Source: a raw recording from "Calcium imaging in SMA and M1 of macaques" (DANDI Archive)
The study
The authors image calcium in deep-layer projection neurons of the supplementary motor area (SMA) and primary motor cortex (M1) of four rhesus macaques, at rest or during arm reaching. They ask how activity differs between these conditions, and whether cells are active in synchrony or in repeating sequences.

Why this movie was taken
It is one of many recordings and belongs to the rest condition: SMA of awake female macaque Q, 5 years old, with no task or stimulus. AAV-delivered GCaMP6f, mainly in projection neurons, brightens as calcium rises with firing. A head-mounted one-photon miniscope images through an implanted gradient-index lens. Left: raw fluorescence, mostly out-of-focus glow. Right: same field, band-passed dF/F above each pixel's 25th percentile in this clip, black 0 to white +3.2% (asinh scale); active neurons appear as bright spots, fine speckle is noise, and tissue movement can outline vessels or steady spots. Steadily bright cells may not show on the right. The clip is 200 frames, 0 to 59.64 s, about 0.3 s apart, each averaging 3 raw frames (10.01 Hz). It was placed around one randomly chosen event from the authors' table; cell and time are not given. Motion and bleaching are uncorrected; scale is not recorded; the view may be rotated or mirrored.

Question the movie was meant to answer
Which spots, if any, change in brightness at rest, when, for how long, and are any changes coincident or independent?

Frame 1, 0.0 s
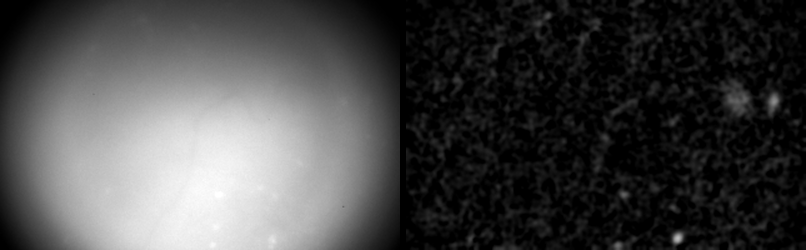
Deep-layer projection neurons of the SMA send axons to motor cortex, brainstem and spinal cord, and in other work they fire before and during movement. Here the monkey is awake with no task, so the recording probes what these cells do when no reach is being asked for. Each spike lets calcium in through voltage-gated channels; GCaMP6f binds it and brightens within roughly a tenth of a second, then dims over several tenths of a second or longer as calcium is pumped out, so the signal reports bursts better than single spikes.

At the start most of the population is quiet relative to its own baseline, and only a few sources stand above it. One compact source, probably a soma, is raised beside a broader, softer patch, which may be a neuron out of the focal plane or blurred neuropil. A second compact source is raised far from them, near the cluster of cells that are bright in raw fluorescence. Most cells in that cluster barely register as dF/F, so they may simply hold much indicator or have steady calcium. A faint curved line follows a vessel and probably reflects slight tissue movement. One frame cannot show whether the raised sources started together.

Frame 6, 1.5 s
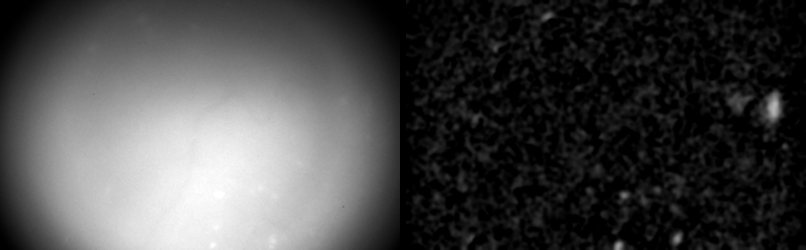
A neuron close beside the compact source raised at the start begins firing, so activity shifts between two cells that nearly touch. The first source dips slightly at 0.3 s and then holds a moderate level. From about 0.9 s the GCaMP6f signal next to it climbs, and it reaches its highest level at 1.5 s. A single spike would peak sooner than this, so the new cell is probably firing repeatedly, each spike adding calcium before the last is cleared. The signal lengthens because the brightest point moves to one side while the first source stays visible, which favours two adjoining cells over one growing soma, although a dendrite could look similar.

Over the same second, the broad patch beside them shrinks and dims, as expected when calcium is cleared after earlier activity. The distant compact source in the cluster also fades, while another bright cell at the field's edge rises slowly. Slight tissue movement could account for these smaller changes, but poorly for the strong local rise. The diffuse glow of the whole field also brightens by about 1% and peaks at 1.2 s; it may report shared activity in out-of-focus tissue, blood flow or breathing.

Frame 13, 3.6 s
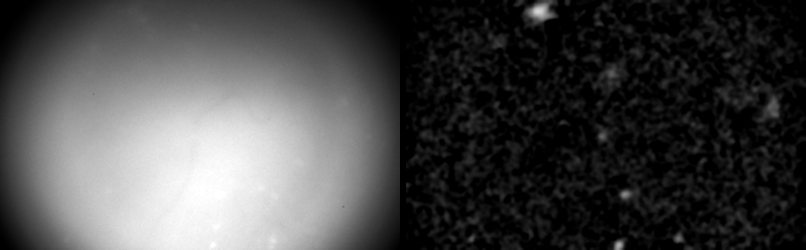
A second distant neuron becomes active as the first winds down, so their calcium rises are staggered, not coincident. The first cell's GCaMP6f signal falls steadily after 1.5 s, losing about two thirds of its height in some 2.5 s, and is faint by 3.6 s. That decline outlasts what GCaMP6f usually shows after a single spike, so firing may have tapered off, although heavy indicator loading can also slow calcium clearance.

Far from it, a source at the field's edge is close to noise until 2.1 s, brightens at 2.4 s and peaks at 3.3 s, then is slightly lower at 3.6 s. A rise of about a second suggests a burst of several spikes. Tissue movement is a poor explanation, since the rise is local and strong. One such succession does not establish a repeating sequence or that one cell drives the other.

A small source between them appears at 2.4 to 2.7 s, but it lies on the line of a vessel, so movement is as likely as firing. A softer patch at 3.6 s is close to noise. One cell in the raw-bright cluster nearly doubles its signal over these two seconds; most other cells stay near baseline.

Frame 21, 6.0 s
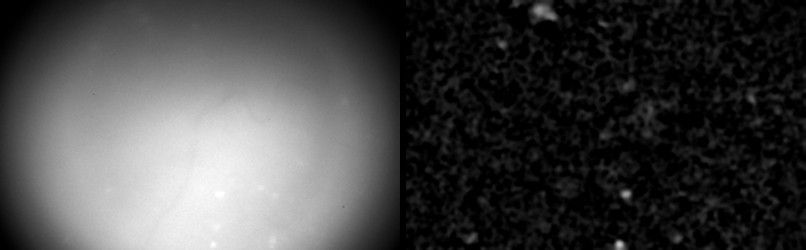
The edge neuron's burst is winding down, and no other cell clearly takes over. Its GCaMP6f signal has been falling ever since its peak at 3.3 s, without a plateau: about two thirds of the peak remains at 4.8 s and a little under half at 6.0 s. This smooth decay, with a time constant near 4 s, is slower than GCaMP6f usually shows after one brief burst. A few late spikes at a falling rate could prolong it, but slow calcium clearance in a cell heavily loaded with indicator, or overlapping signal from a neighbour, would do the same.

The remnant of the first active neuron, near the opposite side, fades by about 5.1 s, as expected when calcium is cleared without renewed firing. Two compact cells in the raw-bright cluster stay raised, and one is still gaining slightly until about 5.7 s. They may be firing tonically, but bleaching or a slight tissue shift could also hold them above baseline, so they are not evidence of coincident activity. A diffuse patch between the active cells comes and goes near the noise and may be out-of-focus neuropil.

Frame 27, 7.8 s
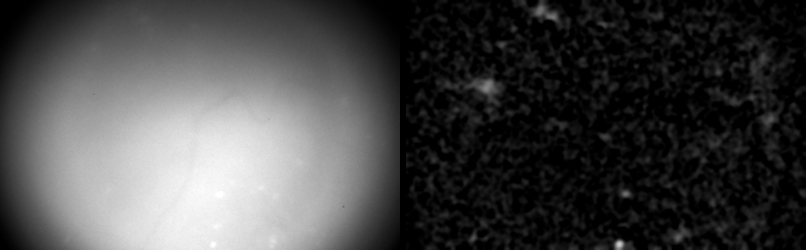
A different neuron, or a small group lying below the focal plane, switches on abruptly while the edge neuron is still winding down. Its location stays at or near noise level through 7.5 s, then a soft-edged patch of GCaMP6f signal appears at 7.8 s. So fast a start fits spikes arriving close together and letting calcium in quickly, unlike the slower climb of the first cell. The blurred outline suggests scattered light from a deeper soma, or a soma with nearby dendrites.

The onset does not come alone. At the same moment the diffuse glow of the whole field rises by about 1%, and a faint band and a thin curved line appear on the opposite side. The glow may be pooled calcium from many out-of-focus processes, in which case this neuron joined a wider event, but blood flow, breathing or a slight tissue shift could also produce these weak changes. Synchrony is therefore possible, not established. Movement alone explains the stronger, local patch poorly.

The edge neuron keeps dimming but remains above baseline, which extends its slow decay. Of the two raised cells in the raw-bright cluster, one weakens somewhat and the other holds steady.

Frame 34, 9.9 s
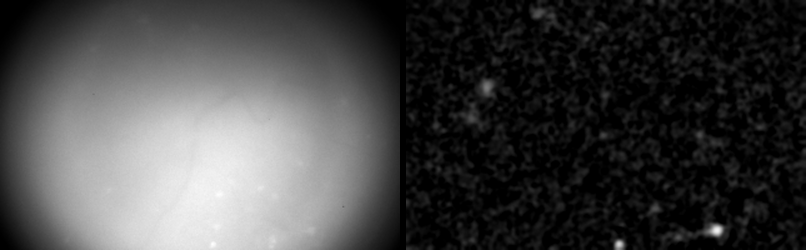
The neuron that switched on at 7.8 s completes its calcium transient, and a distant one then becomes active, so their peaks are staggered. The first keeps rising until 8.4 s, so it probably fired several spikes. Its GCaMP6f signal condenses from a blurred patch to a rounded source, favouring one soma, then halves within about a second and is still raised at 9.9 s, a faster clearance than the edge neuron showed. A weak patch beside it emerges from about 9.0 s, possibly a deeper neighbour.

Near the raw-bright cluster, a compact cell rises to 9.0 s, dips at 9.3 s, then brightens strongly at 9.9 s, suggesting renewed firing. A thin extension toward the cluster is visible at 9.0 s, weakens during the dip and returns at 9.9 s. Because it follows the cell twice within a second, it is probably a dendrite carrying calcium, though a brief tissue shift could contribute. A diffuse patch on the cell's other side shows briefly from about 8.1 to 9.0 s, before the cell's main rise, and may be neuropil or a deeper neighbour.

The edge neuron is weak but not yet at baseline. One cluster cell stays raised while its companion fades to noise, so they do not vary together.

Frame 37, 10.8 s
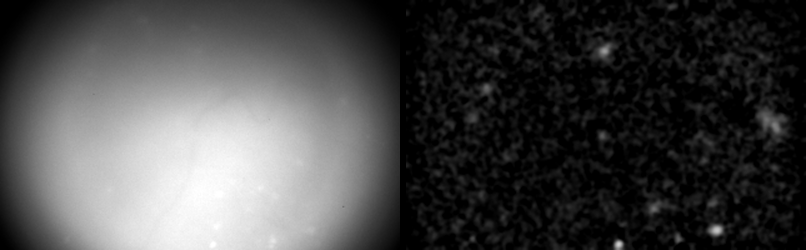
Two more sources become active within about 0.3 s of each other as the glow of the whole field surges, so this is a candidate for coincident activity. Near one side of the field, a broad patch emerges at 10.5 s and is larger and brighter at 10.8 s. Its irregular, soft outline suggests an out-of-focus neuron with dendrites, or several neighbouring cells. Far from it, a more compact source, probably a soma, rises from noise only at 10.8 s. Between 9.9 and 10.8 s the diffuse background climbs by about 2%. It may be pooled calcium from out-of-focus processes, which would point to shared input, but blood flow or breathing could also brighten the field, and chance could explain a single pairing. Uniform tissue movement explains two separate local rises less well.

The compact cell near the raw-bright cluster dims after its rise at 9.9 to 10.2 s, while its thin extension falls to noise by 10.5 s. If this is a dendrite, its small volume could let calcium clear faster than in the soma. The neuron from 7.8 s and its weak neighbour persist faintly, as does the edge neuron, which is now near the noise. One cluster cell remains steadily raised.

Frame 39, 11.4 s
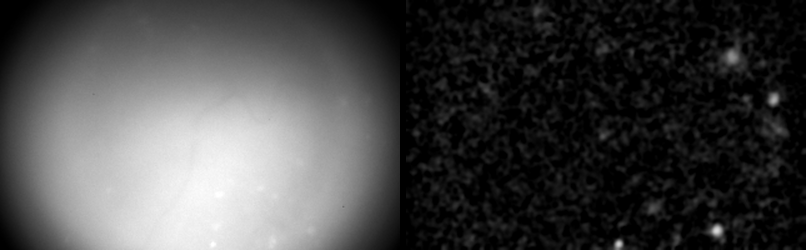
Activity on one side of the field passes among nearby sources with overlapping, staggered calcium rises. A previously quiet neuron appears at 11.1 s inside a diffuse halo, then condenses into a rounded source by 11.4 s; the halo probably combines scattered light and nearby processes. A second, sharper source, probably a soma closer to focus, is only marginal at 11.1 s but strong at 11.4 s, suggesting a rapid burst of spikes. It occupies the site of the compact source that was raised at the start, so this is probably the same cell firing again. It lies beside the broad patch, which fades over the same interval, so the two are probably separate. Shared local input could bring these neighbours close together in time, but one cluster of onsets does not show a sequence.

The compact source that rose at 10.8 s has halved by 11.1 s and is weak at 11.4 s, consistent with only a few spikes before clearance. The whole-field glow peaked at 10.8 s and is now falling, so these two onsets follow that surge instead of sharing its rise. The active cell near the raw-bright cluster regains signal at 11.4 s and the steady cluster cell holds, which argues against a whole-field shift.

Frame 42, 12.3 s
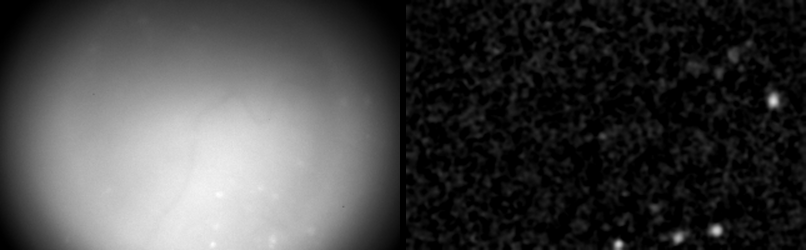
Two neighbouring neurons that became active together now diverge, so whatever input they may have shared does not hold them in step. The sharply focused soma keeps gaining GCaMP6f signal until about 12.0 s and is only slightly lower at 12.3 s. That rise of nearly a second favours a train of spikes over the single rapid burst I suggested. The neuron with the diffuse halo instead fades from 11.4 s and is faint by 12.0 s, as expected if it fired briefly and then cleared its calcium. The broad patch beside the sharp soma also sinks into noise while the soma brightens, supporting separate sources.

In the raw-bright cluster, a cell that is weak at 11.7 s rises at 12.0 s and is clearly active by 12.3 s, probably with renewed or increasing firing. The cells on either side do not rise with it: one stays steady and the other dims slightly. Tissue movement therefore explains this rise poorly, and it adds another staggered onset.

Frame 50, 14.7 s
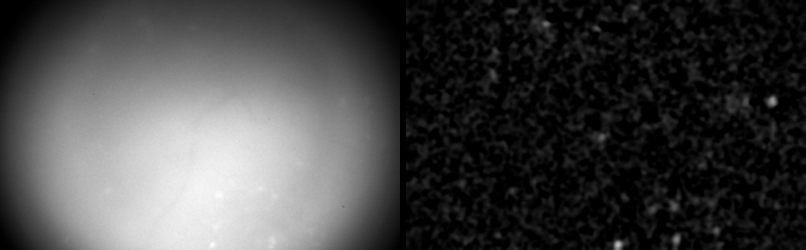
The active neurons are mostly winding down together while no new strong source appears, so this part of the SMA moves toward a quieter state. The sharply focused soma loses GCaMP6f signal smoothly from 12.3 s but is still clearly raised at 14.7 s. Its decay, with a time constant near 3 s, resembles that of the edge neuron and the cell near the cluster, so slow calcium clearance common to these cells may matter as much as tapering firing. In the raw-bright cluster, the cell that rose at 12.3 s is already dimmer by 12.6 s, so it probably fired briefly rather than increasing its firing as I suggested. The cell active since 9.9 s is much reduced, while the steady one barely changes, which argues against bleaching or a field-wide shift causing the declines.

A diffuse patch beside the sharp soma returns at 13.5 to 13.8 s where the broad patch stood at 10.5 to 11.1 s, and is fading at 14.1 s. Both appearances accompany a rise of about 2% in the whole-field glow, so this patch may be neuropil or a deeper neuron taking part in a wider event. A weak patch at the far margin, from about 13.2 s, edges a raw-bright spot while the tissue drifts, so it is probably movement.

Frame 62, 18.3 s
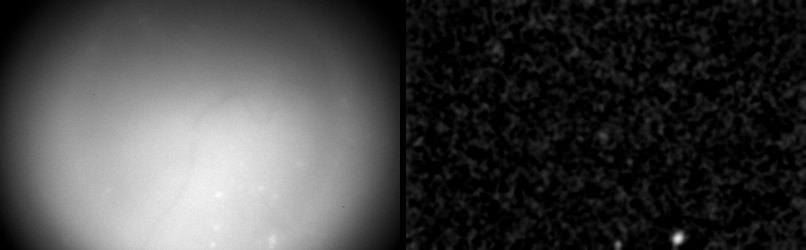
One neuron in the raw-bright cluster starts a strong, sustained bout of firing while most other active cells return to baseline, so the quieter state now has a single prominent exception. This is probably the cell that rose briefly at 12.3 s. Its GCaMP6f signal climbs from 14.7 s, peaks near 16.5 s and is still well raised at 18.3 s. A climb of well over a second points to a train of spikes, and the gradual decline to tapering firing plus slow clearance. Short flanks around the soma near the peak may be proximal dendrites or scattered light.

The sharply focused soma finishes its decay, becoming faint by 16.5 s and lost in noise by 17.7 s. The diffuse patch beside it lasts until about 16.5 s, then also fades, as does a weak patch on the far side by 18.3 s. The cluster cell I called steady dims too, so its calcium is not strictly constant. Its opposite course argues against shared drive or a common brightness change.

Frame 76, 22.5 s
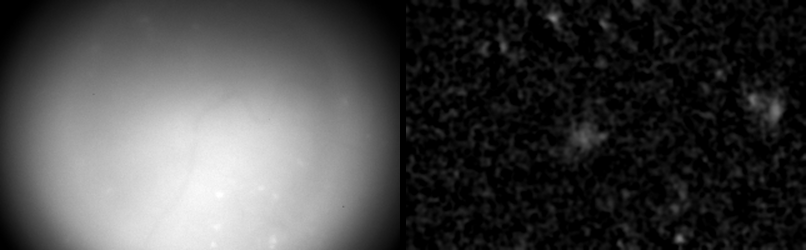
Two separate groups of neurons or processes become active together as the whole-field glow rises, one of the closest coincidences so far. Broad, soft patches in the middle of the field and near one edge are barely above noise at 21.9 s, begin at 22.2 s and are both clear at 22.5 s. Their width suggests out-of-focus neurons or neuropil. From 21.3 to 22.5 s the diffuse background brightens by nearly 2%, as it did around the paired onsets near 10.8 s. If that glow is pooled calcium from out-of-focus processes, shared input could raise all three; blood flow, breathing or chance remain possible. The middle patch has no obvious bright cell beneath it in raw fluorescence, so movement explains it poorly. The edge patch covers the site of the neuron that fired at 1.5 s, so that cell is probably becoming active again; part of the patch lies by a raw-bright spot, where a slight shift may contribute.

The cluster neuron keeps dimming and is only modestly raised at 22.5 s, about six seconds after its peak. Its companion, once steady, sinks to noise. A diffuse patch beside the neuron, clearest at 21.0 s, may be a deeper cell. The weak sources along the far margin, present from 19.8 s, border raw-bright spots that drift at this time and are probably movement.

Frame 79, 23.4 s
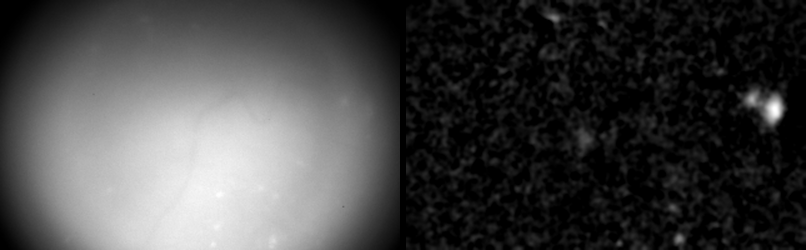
One edge neuron fires increasingly hard while the middle patch weakens, so the two groups that rose together at 22.5 s now part ways and any shared drive was brief. The edge patch separates into two sources. The larger gains GCaMP6f signal at every step and is still rising at 23.4 s; a climb of about a second favours a spike train over one brief burst. It condenses into a rounded shape, probably a soma that now outshines the haze around it. It lies where the first neuron fired at 1.5 s, and its signal is now about twice as strong, so one cell has probably had two bouts at rest, the second the stronger.

Its smaller neighbour follows a different course, weakening at 22.8 s and brightening clearly only at 23.4 s. It is probably a second cell starting or renewing its firing, but it overlies the raw-bright spot, so a slight shift could contribute.

The middle patch is near its peak at 22.5 to 22.8 s and fades only partly by 23.4 s, as the whole-field glow falls away faster. The edge neuron keeps rising through that fall, so its later firing does not simply mirror the glow.

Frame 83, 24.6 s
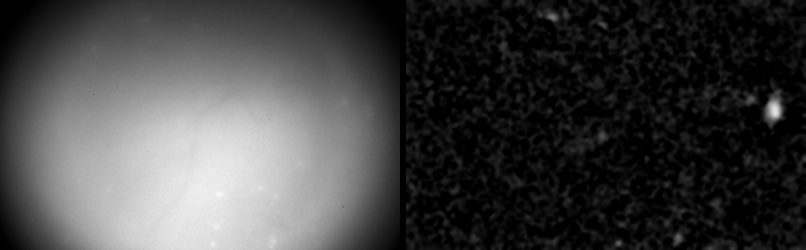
The larger edge neuron has passed its peak and is starting a slow decline, while its smaller neighbour returns to where it stood before its burst, so the pair separates again. The larger cell's GCaMP6f signal peaks at 23.4 to 24.0 s, then loses about a quarter of its height by 24.6 s. That fall continues smoothly with a time constant near 3 s, similar to other cells in this field, so it fits slow calcium clearance after firing stops; sparse late spikes or heavy indicator loading could stretch it.

The neighbour weakens from 23.7 s and is only weakly raised at 24.6 s. Its brightening at 23.4 s was therefore brief, probably a few spikes. Movement could have contributed to its change, but a common shift explains poorly why the adjacent neuron stays strong.

The middle patch sinks to the noise by 24.6 s without a new rise, and the cluster neuron stays weak. No other cell starts a strong transient, leaving one neuron dominating an otherwise quiet population.

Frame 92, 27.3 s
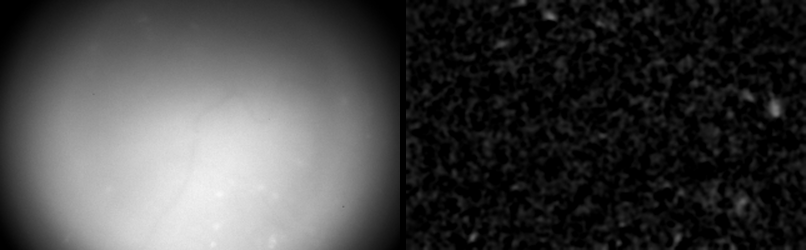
The edge neuron is clearing its calcium while its firing tapers or stops, so the last strong signal in this population is running down. Its GCaMP6f signal falls gradually from 24.6 s and is modest but clearly raised at 27.3 s, nearly four seconds after its peak. The absence of any rebound argues against a fresh strong burst, though sparse spikes or heavy indicator loading could slow the decline. The smaller neighbour stays faint throughout and does not share this time course.

A soft patch, at or barely above noise level through 27.0 s, emerges at 27.3 s some distance from the edge neuron. It may be an out-of-focus neuron beginning to fire, but one weak frame cannot establish that.

A small middle source flickers near noise and is faint by 27.3 s. It lies along a vessel whose curved outline appears faintly at 25.5 and 26.4 s, so movement probably explains it. It sits beside, not within, the broad middle patch of 22.5 s, so its link to the vessel does not count against real activity in that patch.

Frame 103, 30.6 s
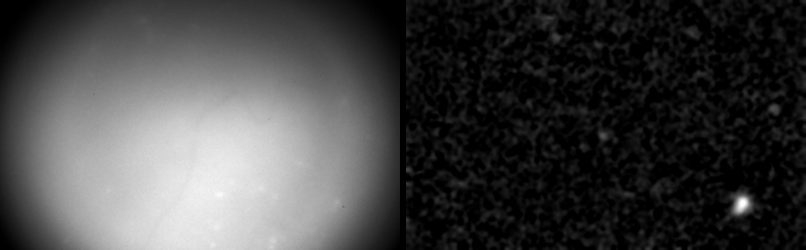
A neuron some distance from the fading edge cell steadily increases its firing and becomes the dominant active cell, confirming that the soft patch at 27.3 s was the start of a real calcium rise. Its GCaMP6f signal stays weak through 27.9 s, grows modestly by 28.8 s, then climbs faster and is strongest at 30.6 s. A rise of about three seconds is too slow for one brief burst, so spikes probably accumulate calcium as the rate increases. The patch condenses into a compact source, probably a soma, and a faint spot also appears there in raw fluorescence, which argues against processing noise.

The earlier edge neuron moves the opposite way, sinking almost to baseline by 30.6 s, so the two are not driven together. Its signal briefly broadens at 28.8 s, perhaps from a few late spikes or nearby neuropil. Its small neighbour is lost by 29.4 s. This looks like another handover between cells, but the overlap does not show that one triggers the other.

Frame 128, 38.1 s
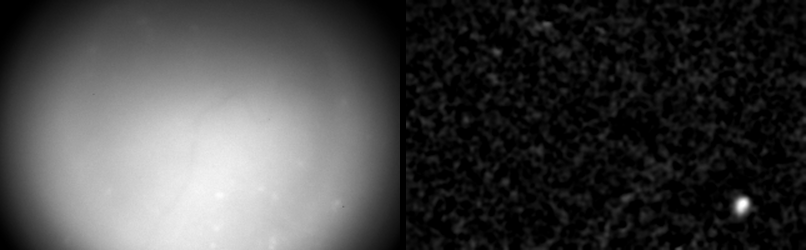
One neuron holds its calcium high for more than seven seconds while the rest of the population stays quiet, the strongest and longest bout so far. The processed signal sits at the display's ceiling from about 31 to 36 s and looks flat, but raw fluorescence shows that it is not: calcium keeps climbing to a peak at about 32.4 to 34.2 s, then falls by about a quarter by 37 to 38 s. Without new calcium, GCaMP6f would normally have dimmed well within this time, so the cell is probably spiking repeatedly, with its rate rising and then starting to drop. A lasting local focus shift could also hold a cell bright, but it would not easily spare the other raw-bright cells.

The previous edge neuron is lost in noise by 31.8 s, ending its long decay. A weak, irregular patch along the far margin, clearest from 33.0 to 35.7 s, borders a raw-bright spot that drifts at this time, so it is probably slight movement. No other cell visibly joins the dominant neuron, so its firing looks independent.

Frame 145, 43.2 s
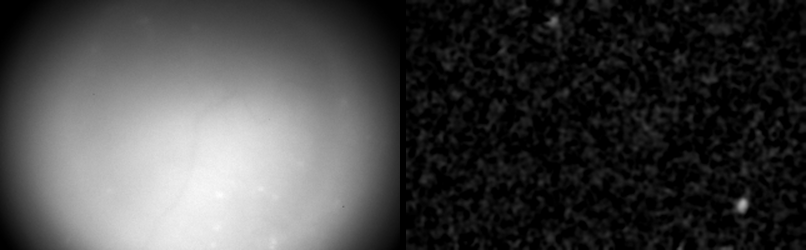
The dominant neuron's long bout of activity is winding down, and no other cell clearly takes over. Raw fluorescence places the start of its decline near 36 s, before the display's ceiling let it show. The GCaMP6f signal holds briefly near 38 s, then falls with no clear rebound, and at 43.2 s it is about half of its level at 38 s but still well raised. The faint spot at this cell in raw fluorescence has also nearly faded, which supports a real loss of signal. The decline is much slower than in any earlier cell, with a time constant near 8 s against 2 to 4 s, so shared clearance kinetics are unlikely to explain it and a falling spike rate probably does. Unusually heavy indicator loading could slow it too.

Along the far margin, the weak patch beside a drifting raw-bright spot flickers on and is probably movement. A separate diffuse patch nearby appears at 40.8 to 41.4 s and is gone by 42.3 s; its quick rise and fall fit brief activity in an out-of-focus neuron or neuropil better than slow drift. The two should not be read as synchronous.

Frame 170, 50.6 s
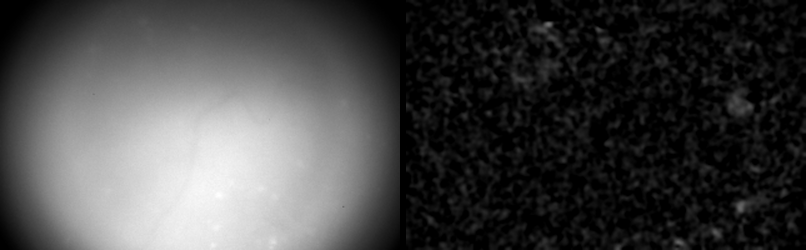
The dominant neuron keeps losing calcium as its long bout runs down, while activity elsewhere becomes weak and scattered. Its GCaMP6f signal levels off from about 45 s, rises slightly again near 48.6 to 48.9 s and is faint and elongated at 50.6 s, some fourteen seconds after the decline began. Clearance alone should be faster, so sparse spiking probably persisted, unless indicator loading or a slow focus drift stretched the decay.

Two soft patches near the middle of the field rise together at 43.5 to 43.8 s. The smaller has largely faded by 45.6 s, while the broader leaves a diffuse haze that fades by 46.8 s. Their onset coincides with a rise of about 1.5% in the whole-field glow, so they may be out-of-focus neurons or neuropil sharing a brief, wider input, though a single weak pairing cannot exclude chance and the glow could also be vascular or respiratory.

A different source near one side is faint at 48.6 s and becomes a rounded patch by 50.0 to 50.6 s, close to where the broad patch lay at the start. A compact spot flickers beside it at 50.3 s, at the site of the sharp soma. The whole-field glow also peaks near 50.0 s. The patch adjoins a raw-bright spot, so slight tissue movement may contribute.

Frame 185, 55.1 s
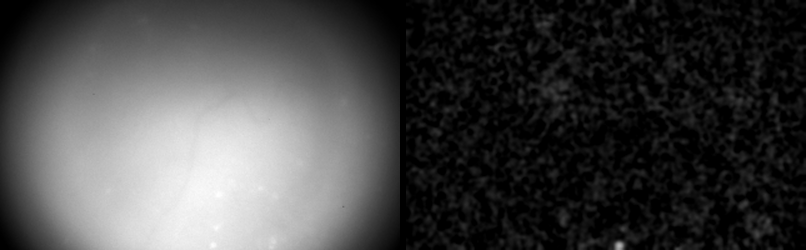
A neuron in the raw-bright cluster raises its calcium as the longest-active cell finally returns to baseline, so activity again shifts between cells. The cluster cell's GCaMP6f signal starts to climb by about 50 s, is clearly stronger by 53.6 s and is still high at 55.1 s. A climb of about four seconds far outlasts one brief burst, so the cell is probably spiking repeatedly. It is the one that stayed raised from about 2 to 17 s. It lies at the field's margin, where focus drift could contribute, but its spot brightens in raw fluorescence without broadening or shifting much, and the other cluster cells show no matching rise.

The long-active neuron is still compact at 51.5 s, then fades to noise by about 54.5 s, ending its slow decline.

The rounded patch near one side stays raised through 53.3 s and is close to noise by 55.1 s. Its persistence makes real activity in a deeper neuron more likely than momentary movement. The small source beside it, clearest at 51.5 to 52.1 s, sits exactly where the sharply focused soma fired at 11.4 s. These two sources were also raised together at the start, so they may share input, though the tissue had drifted to a similar position at both times.

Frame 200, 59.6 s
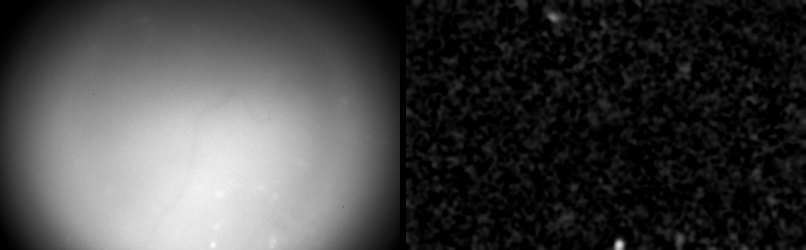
The cluster neuron keeps its calcium high to the end of the clip, and no other neuron convincingly joins it. Its GCaMP6f signal has been strong since about 53.6 s and shows no decay by 59.6 s. Six seconds without clearance suggests continued spiking. Bleaching would lower this signal, but a lasting change of focus could hold this raw-bright cell above baseline.

A branching line appears beside it at 55.7 to 56.9 s and then fades. It does not trace the dark vessel visible nearby, and it coincides with another rise of the whole-field glow, so it may be a dendrite or a bundle of processes carrying calcium; a small vessel changing calibre is also possible.

Along the opposite margin, a source grows from about 55 s and is strongest at 59.6 s. It lies on the edge of a raw-bright spot, and its signal rises and falls with that spot's position, not its brightness, as it did at 7, 22 and 45 s. It is therefore tissue drift, not a neuron becoming active.

A second cluster cell looks weakly raised at 59.6 s, too late to confirm. Over this minute of rest, the strongest activations were individual and staggered. Several weaker ones began together with a rise of the whole-field glow, and no repeating sequence is evident.

